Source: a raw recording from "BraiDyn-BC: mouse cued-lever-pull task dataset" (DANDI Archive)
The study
25 water-restricted, head-fixed mice were trained over 15 sessions to pull a lever with the right forelimb within 1 s of a tone and hold it for a water drop, while the dorsal cortex was imaged. The collection was made to relate cortex-wide activity to movement and to behavioural change during learning.

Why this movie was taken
It is one excerpt of many, from training day 14 (97 of 179 trials rewarded), not chosen for its content. Awake female VGluT1-Cre::Ai162 mouse VG1-GC#54, 128 days old; GCaMP6s in excitatory neurons, imaged through intact skull, reports population calcium, not single cells. Left panel: blue-excited fluorescence. Right panel: blue minus violet dF/F against each pixel's 25th percentile in this clip, -6.5% (black) to +24.5% (white); some blood-flow signal may remain on vessels. Olfactory bulbs top, visual cortex bottom, left hemisphere left; the picture may be mirrored or rotated. 199 frames over 0-59.4 s, about 0.3 s each (9 raw frames averaged), so faster events blur. No spatial scale. Tones with successful pulls: 3.9, 22.2, 33.8, 54.0 s; water: 4.1, 22.5, 34.0, 54.3 s; tone with too short a pull: 11.3 s. Other pulls, licking and body movement occur between trials.

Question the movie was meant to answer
Does activity across the dorsal cortex change around tones, pulls, licking, water and other movement, and if so where and when?

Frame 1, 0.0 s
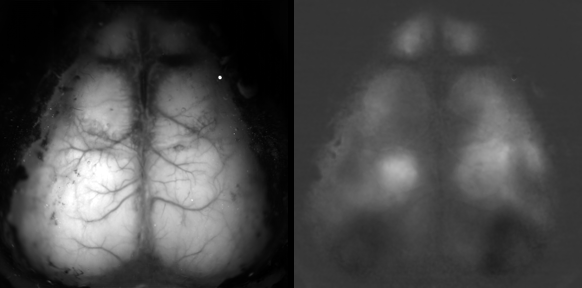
The dorsal cortex of this awake, head-fixed mouse is already active almost 4 s before the first tone. Excitatory neurons carry GCaMP6s, which brightens as spiking and synaptic input raise their calcium, so each region's signal sums thousands of cell bodies, dendrites and axons. Frontal motor areas help plan and drive the forelimb and tongue. The somatosensory areas behind and lateral to them receive touch and limb-position signals through the thalamus, while visual cortex lies at the back and the olfactory bulbs in front. The trained mouse links a tone to a right-forelimb pull and then water, and the experiment asks which of these networks each event engages. Limb control is largely crossed, but licking and whole-body movement usually recruit both hemispheres.

Now, a compact patch in the left parietal region, probably hindlimb or trunk somatosensory cortex, stands well above its 25th-percentile level. Its right counterpart is active too, but more broadly, extending laterally and forward. Both bulbs are raised, perhaps from sniffing, whereas posterolateral visual areas sit below their reference level. This pattern would suit body movement or a posture change between trials; the lick sensor first registers contact at 0.2 s, inside this averaged frame, and the load sensor reads near its session average. GCaMP6s's slow decay means some signal may outlast earlier activity. Residual blood-flow signal could contribute to the dark visual patches.

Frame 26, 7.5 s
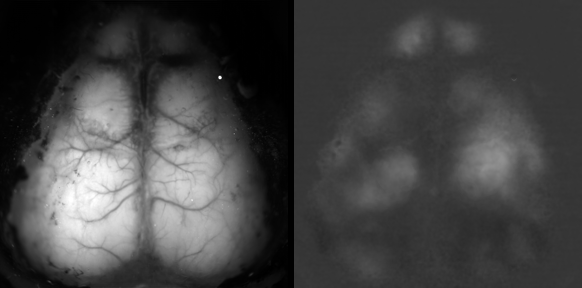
The cortex passes from a quiet pre-tone state into a brief, widespread activation around the first rewarded pull. Somatosensory and frontal activity fades by 3.6 s, just before the tone, leaving visual and posterolateral cortex as the most active areas. That is probably a lull in movement, with no licks recorded from 1.9 to 4.1 s, while visual areas rise independently.

At 4.2 s frontal cortex has already reached half its rise, one 0.3 s step before parietal and lateral somatosensory cortex, and all peak together in both hemispheres near 4.8 s while visual cortex stays raised. The pull (4.0-4.4 s), water (4.1 s) and licking (4.1-7.2 s) overlap, so they cannot be separated. Left somatosensory cortex exceeds the right at 4.8-5.1 s, which would suit right-forelimb feedback if the picture is not mirrored. By 6.3 s the activation has shrunk to paired parietal patches, and midline vessels stand out, suggesting leftover blood-flow signal.

From 6.6 s, just after an uncued pull at 6.4 s, lateral and parietal cortex strengthen on the right instead, and remain about 6 percentage points above the left to 7.5 s. A right-forelimb pull should favour the left, so other limb, trunk or mouth movement probably joins it. The bulbs stay raised throughout, which weakens my earlier link to a particular sniffing bout.

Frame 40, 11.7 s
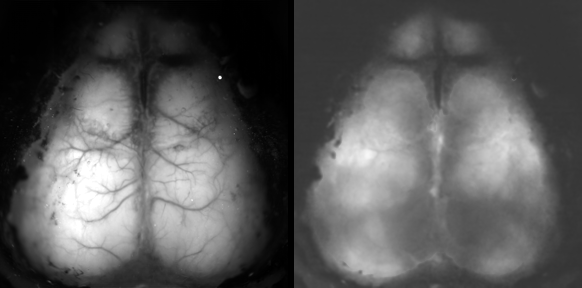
The cortex goes from a lull into a widespread activation around the tone and too-short pull at 11.3 s. By 8.1 s the parietal rebound has faded, most clearly on the right, so that movement was probably brief. Posterior visual cortex then rises from 9.6 s, left first and more strongly, reaching a strong left-sided peak by 10.8 s while frontal areas stay fairly quiet, much like the lull before the first tone.

By 11.1 s somatosensory cortex, and more weakly frontal cortex, is already rising on both sides. The lick sensor registers contacts from 10.7 s, so movement and its mouth feedback began before the tone, although somatosensory cortex starts to lift at about 10.5 s and 0.3 s averaging leaves the exact order uncertain. At 11.7 s lateral somatosensory and frontal cortex are strongly active in both hemispheres, with a hot spot in left lateral cortex, possibly forelimb or mouth territory. Medial posterior cortex lags.

No water follows this pull, so such a broad response does not require reward; the brief pull at 11.4 s, the licking and the tone could all drive it. The bright midline sinus suggests blood-flow or brain-motion signal adds to it.

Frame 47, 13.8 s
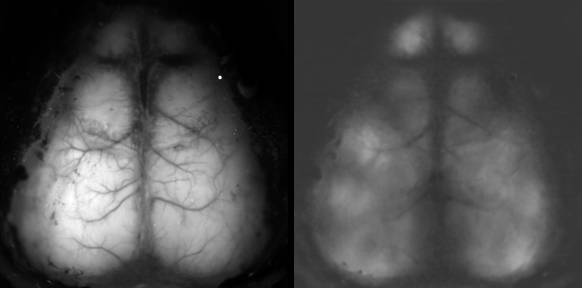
The cortex completes its response to the failed pull, with activity peaking in somatosensory and motor areas before shifting to the back. The left lateral hot spot gains a right counterpart by 12.0 s, and both are intense at 12.3 s along with frontal and parietal cortex. This pairing fits mouth territory engaged by licking better than the pulling forelimb alone, and the lick sensor did register contacts until 12.1 s.

Posterolateral visual cortex climbs by 12.6 s and dominates both hemispheres at 13.2 s, as frontal cortex falls sharply. Arousal or visual input during movement could drive this late rise. By 13.8 s activity has faded broadly, leaving patches in left lateral somatosensory cortex and right posterolateral cortex. The bulbs peak last, at about 13.5 s, perhaps through sniffing.

Frontal and somatosensory signals lose half their height in roughly 0.5-1 s. That matches the 0.4-0.7 s mean half-decay measured for GCaMP6s in transgenic mice (PMC4177405), so an abrupt end to firing, as the mouse stops licking, could explain most of it. The midline sinus and large veins also turn from bright or faint to dark, so imperfectly corrected blood absorption may add to the decline.

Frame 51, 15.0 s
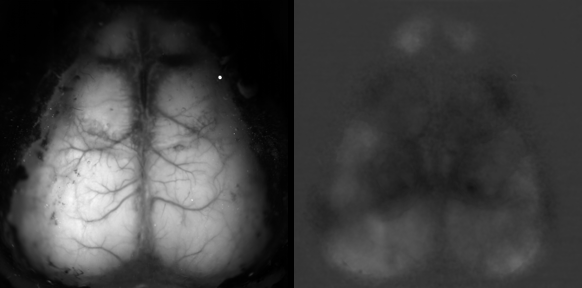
The cortex settles back into the quiet somatomotor state seen before both tones, and visual cortex is again the part that becomes active. Frontal, parietal and lateral somatosensory signals sink steadily from 13.8 to 14.7 s, with the left lateral patch outlasting its surroundings, and central regions end below their reference level. This probably reflects the end of movement plus GCaMP6s decay: the last lick contact was at 12.1 s and the load sensor drops to half its session average. Blood volume rising after the earlier activity could exaggerate the dip, so it need not mean active inhibition.

Left posterior cortex is nearly quiet at 14.4 s, then brightens abruptly by 14.7 s, while the right posterolateral patch, which never fully faded, hardly changes. By 15.0 s both posterolateral peaks have weakened, leaving a more even posterior activation. Such a fast, left-sided onset looks like a fresh event, perhaps visual input, an eye movement or spontaneous activity, rather than a remnant of the pull.

The olfactory bulbs fade too, so their activity does fluctuate, and sniffing remains possible.

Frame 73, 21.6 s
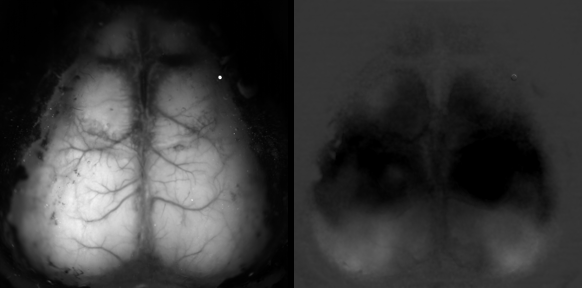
The cortex swings between brief somatosensory activations and deep lulls, then reaches its quietest somatomotor state just before the next tone. Parietal cortex is active on both sides at 15.9-16.2 s, after an uncued pull at 15.3 s, while a right posterior visual patch flares without a left counterpart. By 17.1 s both somatosensory regions have dropped below reference while medial posterior cortex, probably retrosplenial and medial visual, stays raised. Another uncued pull with licking at 17.3-17.7 s is then accompanied by a brief bilateral rise in frontal cortex at 17.7-18.0 s, together with parietal and visual cortex. The parietal patches fade last, at 18.3-18.6 s, probably carrying limb feedback.

The lull then deepens. Its outline follows somatosensory territory and spares the midline at 20.4 s, suggesting reduced neural firing, although blood signal may deepen it. The load sensor drops to 0.3-0.5 of its session average from 18 s, with no pull or lick, so the mouse is nearly still; active inhibition cannot be shown here. Faint lateral frontal patches appear on both sides at 20.7 s, so this motor region can activate without recorded movement. At 21.6 s the lull spreads into frontal cortex as posterolateral visual areas brighten. The bulbs also fall to or below reference from 20.1 s, fitting a general drop in movement or sniffing.

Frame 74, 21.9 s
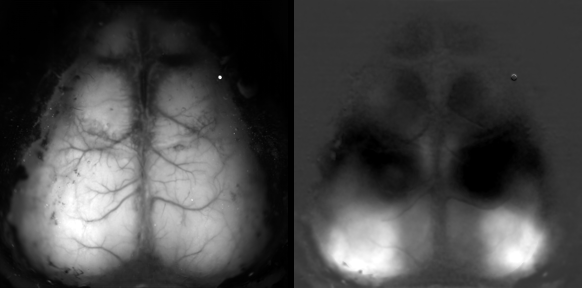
Excitatory neurons in visual cortex activate strongly in both hemispheres while somatosensory cortex stays in its lull. The faint posterolateral rise of 21.6 s becomes, within one 0.3 s step, two large, near-saturated patches that fall off sharply toward weaker medial posterior cortex, probably outlining primary visual cortex. The left patch also brightens in the blue-excited fluorescence, and vessels stay dark across the active tissue, both favouring calcium over a blood-flow artefact.

Because the rise began before the 22.2 s tone, the tone and water cannot have started it. Visual input, an eye movement or a spontaneous state change could; visual areas also led before the earlier tones, though that may be chance.

Right parietal cortex remains deeply below reference, while the left dip eases at its posterolateral edge. Narrow strips beside the midline rise slightly, perhaps medial motor or retrosplenial cortex. Frontal areas and bulbs stay low, so no movement-like somatomotor response has begun.

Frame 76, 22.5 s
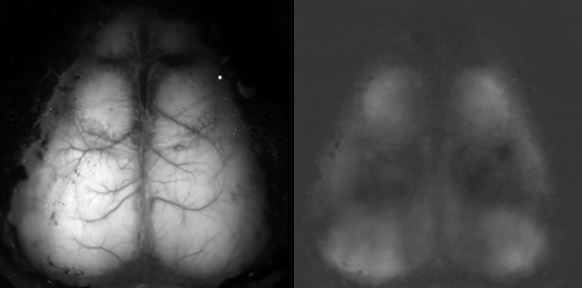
Frontal motor cortex switches on in both hemispheres around the tone, while visual activity collapses and somatosensory cortex leaves its lull. By 22.2 s paired lateral frontal patches have risen from below reference, probably anterolateral motor cortex, a mouth and face motor field that overlaps the rostral forelimb area (PMC10255067). The patches precede the water and the first lick contacts at 22.5 s, so reward cannot have started them. The tone at 22.2 s and the pull at 22.4 s fall within the same averaged frame, so hearing the tone, preparing the pull and starting it cannot be told apart. Similar but fainter patches at 20.7 s came without any of these. Their near symmetry argues against a purely right-forelimb command.

Parietal cortex is still well below reference at 22.2 s and only returns to about reference by 22.5 s, when lateral strips also rise faintly. This frontal lead would suit planning before limb and mouth feedback, though somatosensory cortex is not yet strongly active.

Visual cortex loses about half its signal in the first 0.3 s, at the fast edge of reported GCaMP6s decay in transgenic mice (PMC4177405), so its firing must have stopped abruptly; imperfect correction for blood or brain motion may contribute.

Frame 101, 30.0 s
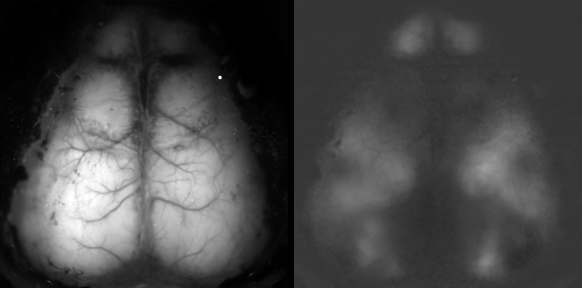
Somatosensory cortex now takes over from frontal cortex after the rewarded pull, then stays active for seconds while the mouse drinks and keeps moving. By 23.7 s, 1.2 s after water, activity runs along both frontal and lateral margins, probably including mouth areas engaged by the licking, which lasts from 22.5 to 27.9 s. Parietal cortex has risen more on the left, which would suit right-limb feedback if the picture is not mirrored. This order supports the earlier frontal lead, although the bright midline sinus again suggests some blood-flow signal.

Frontal activity wanes by 24.9 s, leaving paired parietal patches while visual cortex sinks slightly below reference. The patches persist to 30.0 s, longer than GCaMP6s decay alone should allow. The load sensor stays well above average until 28 s, so limb or trunk input probably continues. At 27.6 s, as an uncued pull begins (27.4-27.9 s), right somatosensory cortex strengthens forward and laterally and far exceeds the left. A right-forelimb pull alone should not do this, so an accompanying left-limb or posture movement is likely.

By 30.0 s lateral somatosensory bands have joined in on both sides while the bulbs remain strong, perhaps reflecting whisking with sniffing. Narrow strips of medial visual cortex also activate, strongest on the right from 28.8 s, unlike the broad pre-tone visual event.

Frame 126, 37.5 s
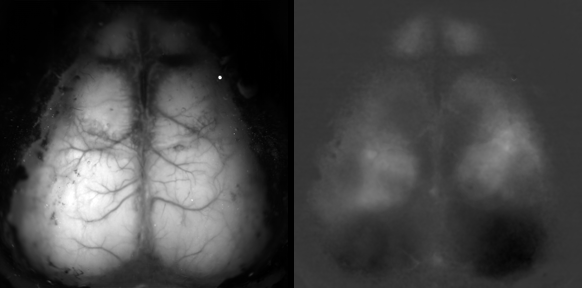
The cortex alternates between somatosensory and visual states, then repeats its rewarded-pull sequence. By 31.2 s the parietal and lateral bands have mostly collapsed and visual cortex is active on both sides. Somatosensory cortex rebounds from 31.5 s, as brief licking is recorded, and is broad at 32.4 s before falling again.

In the frame starting at 33.6 s, mostly before the 33.8 s tone, visual cortex is intensely active while frontal cortex lies below reference. A similar pattern at 31.2 s, without a tone, suggests that visual activation accompanies somatomotor lulls, perhaps stillness, rather than specifically anticipating the tone.

Frontal cortex then leads again: it is half-way up on both sides by 34.2 s, just after the pull begins at 33.9 s, whereas lateral and parietal somatosensory cortex get there only at 34.8-35.1 s. All are active bilaterally by 35.1 s, fitting the pull and the licking that lasts from 34.0 to 37.5 s. Frontal activity then wanes and paired parietal patches persist to 37.5 s, the right extending forward and laterally, as after the previous reward, but without an uncued pull this time. Visual cortex drops far below reference by 36.3 s and stays deeper on the right. Reduced firing is possible, but its timing after strong activity also fits uncorrected blood-volume increase.

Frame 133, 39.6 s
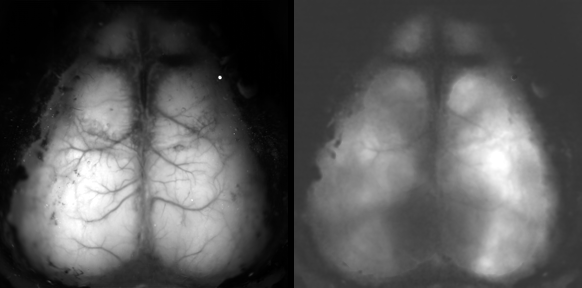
Excitatory neurons in both hemispheres, and most strongly the right, activate together around an uncued lever pull at 39.5-39.7 s with a lick contact, more than 5 s after water and with no tone. First the post-reward state runs down: parietal and lateral activity fades to 38.4 s, after licking stopped at 37.5 s. Visual cortex meanwhile climbs back from its dip, the deeper right side lifting mostly between 37.8 and 38.4 s. That recovery could be returning firing or blood volume normalising.

By 39.0 s both parietal and posterolateral visual regions rise modestly, before the pull is registered. Right parietal, lateral and frontal cortex then surge over two 0.3 s steps, nearly saturating in somatosensory cortex by 39.6 s, with a weaker left response. The right forelimb should drive the left hemisphere, so left-limb, whisker or trunk movement probably accompanies the pull if the picture is not mirrored, and the breadth suggests arousal too. Vessels and midline stay dark against active tissue, favouring calcium.

Visual cortex joins in, while medial posterior cortex, probably retrosplenial and medial visual, stays comparatively quiet. My link between visual activation and stillness therefore cannot be general, since visual and somatomotor areas can also rise together.

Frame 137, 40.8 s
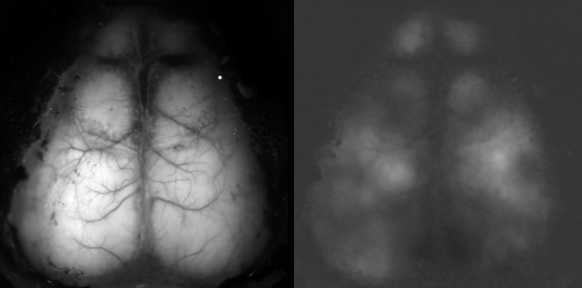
The right-biased activation peaks and burns out in about a second, leaving the paired parietal pattern seen after earlier bouts. Right somatosensory cortex peaks at 39.9 s, with its saturated core enlarged, while left lateral and parietal cortex still climb. By 40.2 s the right is falling, but the left parietal region has sharpened into a compact patch. This lag suggests that a movement starting on one side drew in the other limbs or trunk, though spread through the callosum or a posture change is possible.

Frontal and visual activity drops steeply by 40.5 s, and right visual cortex, initially the stronger side, is near reference by 40.8 s while the left stays faintly active. Parietal cortex outlasts both, probably because limb or trunk feedback continues after the motor and arousal drive ends. Medial posterior cortex dips below reference, so rising blood volume may exaggerate the fall. The bulbs stay raised, suggesting that their activity is not tied to this burst.

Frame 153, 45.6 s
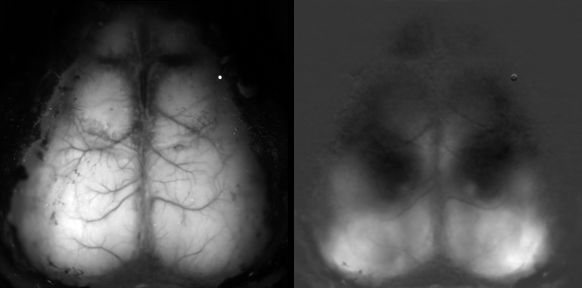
The cortex runs through another full cycle without a tone, from movement activity to its opposite, a visual state with somatosensory cortex silenced. Frontal and lateral bands re-activate modestly on both sides by 41.7 s, during an uncued pull (41.4-42.0 s) with licking (41.4-42.8 s), so the burst did not simply end; a second movement followed. At 42.0 s left visual cortex flares to near saturation, more than twice the right, while somatomotor areas are active, and loses about half of this in the next 0.3 s. An eye movement or one-sided visual input during the pull could explain it. By 43.2 s frontal activity is waning and broad, nearly symmetric parietal patches remain, fitting continued limb or trunk feedback.

These patches fade sharply by 44.1 s, as visual cortex sinks far below reference, deeper on the right. It is still low at 45.0 s, yet intensely active on both sides by 45.6 s, while parietal and frontal cortex and the bulbs lie below reference. This reversal within 0.6 s is fast for blood volume, favouring a real neural onset, although blood may have deepened the preceding dip. The load sensor falls to 0.3 of its average for 44-46 s, so the mouse is nearly still. The pattern, including raised midline strips, matches 21.9 s, yet the next tone is over 8 s away, so it is probably a recurring internal or stillness-related state rather than tone anticipation.

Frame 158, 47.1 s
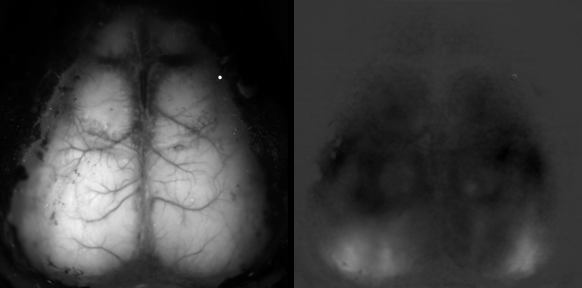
The visual state breaks up region by region, and most of the dorsal cortex then sinks into a broad lull with no tone. At 45.9 s the central visual territory, probably primary visual cortex, loses much of its signal in one 0.3 s step. Medial posterior cortex and the midline strips stay raised while parietal somatosensory cortex reaches its deepest trough of this episode. These medial areas, probably retrosplenial and medial motor, therefore outlast the visual burst.

By 46.5 s the parietal trough has largely filled and the bulbs are back near reference. The lever sensor registers a short uncued pull at 46.2-46.5 s, which could supply limb feedback, but neither frontal nor somatosensory cortex rises above reference and the load sensor stays low. A small forelimb movement can thus occur with very little cortical recruitment. Posterolateral visual cortex strengthens again, most clearly on the left, so this is probably a second, more restricted visual event.

Medial activity is gone by 47.1 s, when frontal, parietal and especially lateral somatosensory cortex lie below reference and only posterolateral patches remain active. Quiet firing during near-stillness would fit, though a signal drop this widespread could also include uncorrected blood volume.

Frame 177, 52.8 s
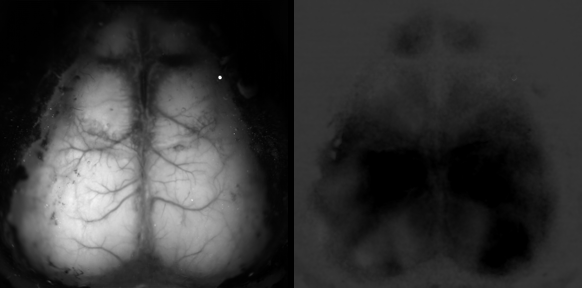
The cortex stays in a low-somatosensory state for over 5 s, while frontal and visual areas fire in separate brief episodes. Parietal cortex remains below reference in both hemispheres, deepest at 48.9, 50.7 and 52.8 s, and the bulbs are low too. The load sensor stays at 0.4-0.7 of its average, fitting little limb feedback or sniffing, though the mouse is not wholly still: it makes brief uncued pulls at 47.8 and 49.4 s, with one lick contact at 47.9 s. Such slow, cortex-wide swings might reflect drowsy or quiet wakefulness.

Paired frontal patches rise at 47.7-48.0 s, with that pull and lick, which supports a motor role. Equally strong patches at 51.9 s come without a recorded pull or lick, so frontal activation is not specific to them. Both pairs lie closer to the midline and farther back than those at 22.2 s, so they need not be the same motor area.

Visual activation is now lopsided: strong on the left at 49.8-50.1 s, after the second pull, then on the right at 51.9 s with left visual cortex low. One-sided visual input, an eye movement or spontaneous activity could do this, and a single shared stillness signal explains it poorly. Right visual cortex then plunges below reference by 52.8 s, too far for GCaMP6s decay alone, and the sinus, bright at 51.9 s, points to some blood-flow contribution.

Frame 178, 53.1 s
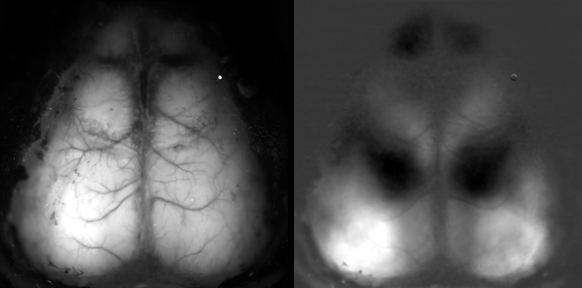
Excitatory neurons in visual cortex fire strongly in both hemispheres again, most intensely on the left, 0.9 s before the next tone. Right visual cortex goes from far below reference to strongly active in one 0.3 s step. Residual blood signal may have deepened the preceding dip, but blood volume should not reverse this fast. The left patch also brightens in the blue-excited fluorescence while veins stay dark across it, so a real calcium rise is likely.

Medial posterior cortex rises moderately, as do paired bands running from the midline into frontal cortex, probably medial and secondary motor areas. Parietal somatosensory cortex stays deeply suppressed, though its dark territory shrinks to compact cores, and the bulbs fall further, which suits a mouse still at rest.

The pattern closely matches 21.9 and 45.6 s. Because 45.6 s was far from any tone, a recurring network state remains likelier than tone anticipation; the two hemispheres acting together again suggests a shared drive this time.

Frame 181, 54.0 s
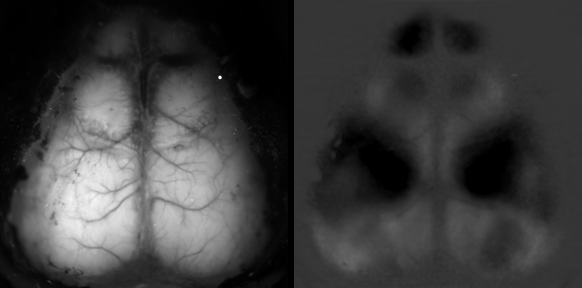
The visual burst runs down before the tone, and somatosensory cortex sinks into an even deeper, wider trough just as the trial begins. Left visual cortex loses its near-saturated peak by 53.4 s, while medial posterior cortex and the strips beside the midline strengthen slightly. Medial areas therefore outlast the visual peak, as at 45.9 s, supporting a repeated visual-to-medial sequence.

By 53.7 s all of these areas are fading together. The parietal trough, slightly shallower at 53.4 s, then spreads forward and laterally, probably into forelimb and whisker or mouth territory, and the bulbs deepen too. Reduced firing during stillness fits that somatosensory outline, but so shared a decline could include blood volume rising after the visual burst.

At 54.0 s frontal cortex keeps only faint lateral patches, already present at 53.7 s, so no new tone or pull response is evident. This successful pull thus starts from a deep somatosensory lull, unlike the 11.3 s trial, where activity was already rising.

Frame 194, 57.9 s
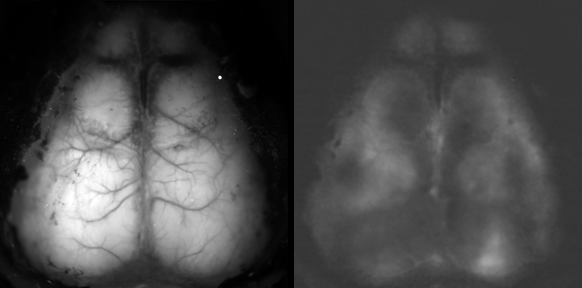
Frontal motor and lateral somatosensory cortex activate first after this rewarded pull, and parietal cortex follows from its deep lull. At 54.3 s, just after the pull begins (54.2 s) and as licking starts, frontal cortex has already risen on both sides while parietal cortex is still well below reference. By 54.6 s frontal and lateral bands are stronger, especially on the right, and parietal cortex has only reached reference. This repeats the frontal lead at 22.5 s and fits motor drive and licking preceding limb or trunk feedback.

The left parietal region rises by 55.2 s, ahead of the right, and stays stronger to 57.9 s. The mouse holds the lever until 56.7 s, so a sustained left bias fits right-forelimb posture and feedback if the picture is not mirrored, as after the 22.2 s pull. More lateral cortex, perhaps whisker territory, recovers later. Body load reaches its maximum of the clip (2.7 times average at 56-58 s) without a comparably large cortical signal, and the sinus peaks around 55.8-56.7 s, so blood-flow or brain-motion signal contributes near the midline.

The bulbs recover only by 57.9 s despite continuous licking, weakening their link to licking or general movement. A compact right visual patch appears at 57.3 s and strengthens without a left counterpart, a separate local event unlike the bilateral bursts.

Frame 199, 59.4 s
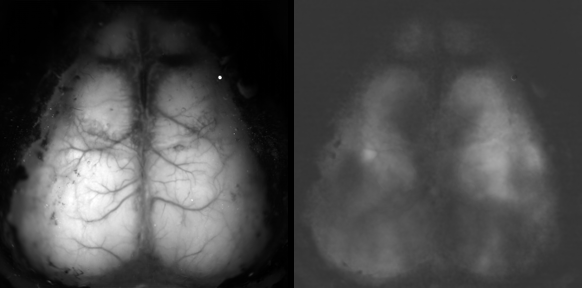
The post-reward activation moves from left to right somatomotor cortex while visual cortex fires on one side at a time. Left parietal activity shrinks to a compact, persistent lateral focus, perhaps forelimb cortex, as the mouse pulls the lever again (58.0-59.3 s) and keeps licking. On the right, a lateral focus brightens at 58.2 s, perhaps whisker or mouth cortex, then frontal and parietal areas strengthen to 59.4 s. Right-biased activity also arose with the uncued pulls at 6.4, 27.4 and 39.5 s, but again at 36-37 s without a pull. A posture or left-limb movement accompanying some repeat pulls is therefore possible, though so few events prove little.

Left visual cortex is still quiet at 58.2 s, rises by 58.5 s, nearly saturates at 58.8 s and has largely faded by 59.4 s, while the right patch wanes. This revises my reading of the right patch as isolated: the two sides were active in succession, perhaps through separate visual inputs, an eye movement or spontaneous activity. The left burst occurs during ongoing pulling and licking, as at 42.0 s, further weakening the stillness link. It halves in about 0.3 s, slightly faster than the 0.4-0.7 s mean half-decay reported for transgenic GCaMP6s (PMC4177405), so firing probably stopped abruptly and residual blood signal may contribute.

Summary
Excitatory neurons across this dorsal cortex work as linked regional networks, and their pooled GCaMP6s signal shows the cortex moving among recurring states. In one, frontal, lateral and parietal somatosensory areas activate, probably driving movement and receiving limb, trunk or mouth feedback. This state followed the rewarded pulls (4.8, 23.7, 35.1 and 54.6-57.9 s), surrounded the failed pull with its licking (11.1-12.6 s), and arose with uncued pulls, most strongly in the right-biased burst at 39.6-40.8 s.

In the opposite state, both visual cortices fire while parietal cortex lies low (21.9, 45.6, 53.1 s), when the load sensor shows little movement. Visual and somatomotor areas can also be active together (12.9, 39.6, 42.0, 58.8 s), the last two mainly in left visual cortex. A quieter state, with somatosensory cortex and bulbs low, lasted from about 47 to 54 s despite two brief pulls. After rewards, parietal activity outlasted frontal activity for seconds while licking continued (24.9-27.9, 36-37.5 s), and the clip ends with right-biased activity during another pull.

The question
Yes for movement, only partly for the separate events. Frontal and somatosensory activity rose and fell with the load sensor across 2 s periods (rank correlation 0.78 for frontal, about 0.5-0.6 for lateral and parietal cortex, near 0 for visual). Two earlier sessions of this mouse gave similar somatomotor values, but visual values of 0.4-0.5. The midline sinus followed load even more closely (0.85), so some blood-flow or motion signal is included. Frontal cortex led parietal cortex by 0.3-0.9 s after all four rewarded pulls (4.2, 22.2, 34.2, 54.3-54.6 s), and broad bilateral activation followed within about a second of water. The unrewarded pull also recruited wide cortex, so water is not required. Not every pull did so: those at 46.2 and 47.8 s recruited little.

Tone, pull, water and licking fall within fractions of a second and cannot be separated here. In another mouse, six tones that drew neither pull nor lick gave no consistent cortical change, which favours movement over the tone, though few trials were available. Visual cortex was often active before tones (21.9, 33.6, 53.1 s), but also far from one (45.6 s).

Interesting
1. Visual cortex bursts bilaterally while parietal cortex is low (21.9, 45.6, 53.1 s), and medial areas outlast two of these bursts (45.9, 53.4 s). The same pairing appears near the start of two earlier clips of this mouse, also at low load. It could be an internal state, light or an eye movement; saccades drive mouse visual cortex even without retinal input (PMC9534749). I am confident it recurs, but unsure of its cause. Pupil and eye video, plus recording in darkness, would test this.

2. Left somatosensory cortex rose more after all four rewarded pulls (weakly at 33.9 s), and longest during the long lever hold of 54.2-56.7 s, whereas several uncued pulls came with right-biased activity (6.6, 27.6, 39.6, 59.4 s). The trained pull might use the right limb alone, while repeat pulls involve posture or the left limb. The two earlier sessions did not show this split consistently, so my confidence is low; limb tracking over many trials would test it.

3. Visual cortex falls far below reference after activity, deeper on the right (36.3-37.5, 44.1 s). Reduced firing or uncorrected blood volume could explain it; I lean towards a blood contribution, with moderate confidence. Inspecting the violet channel separately, or recording spikes there, would distinguish them.

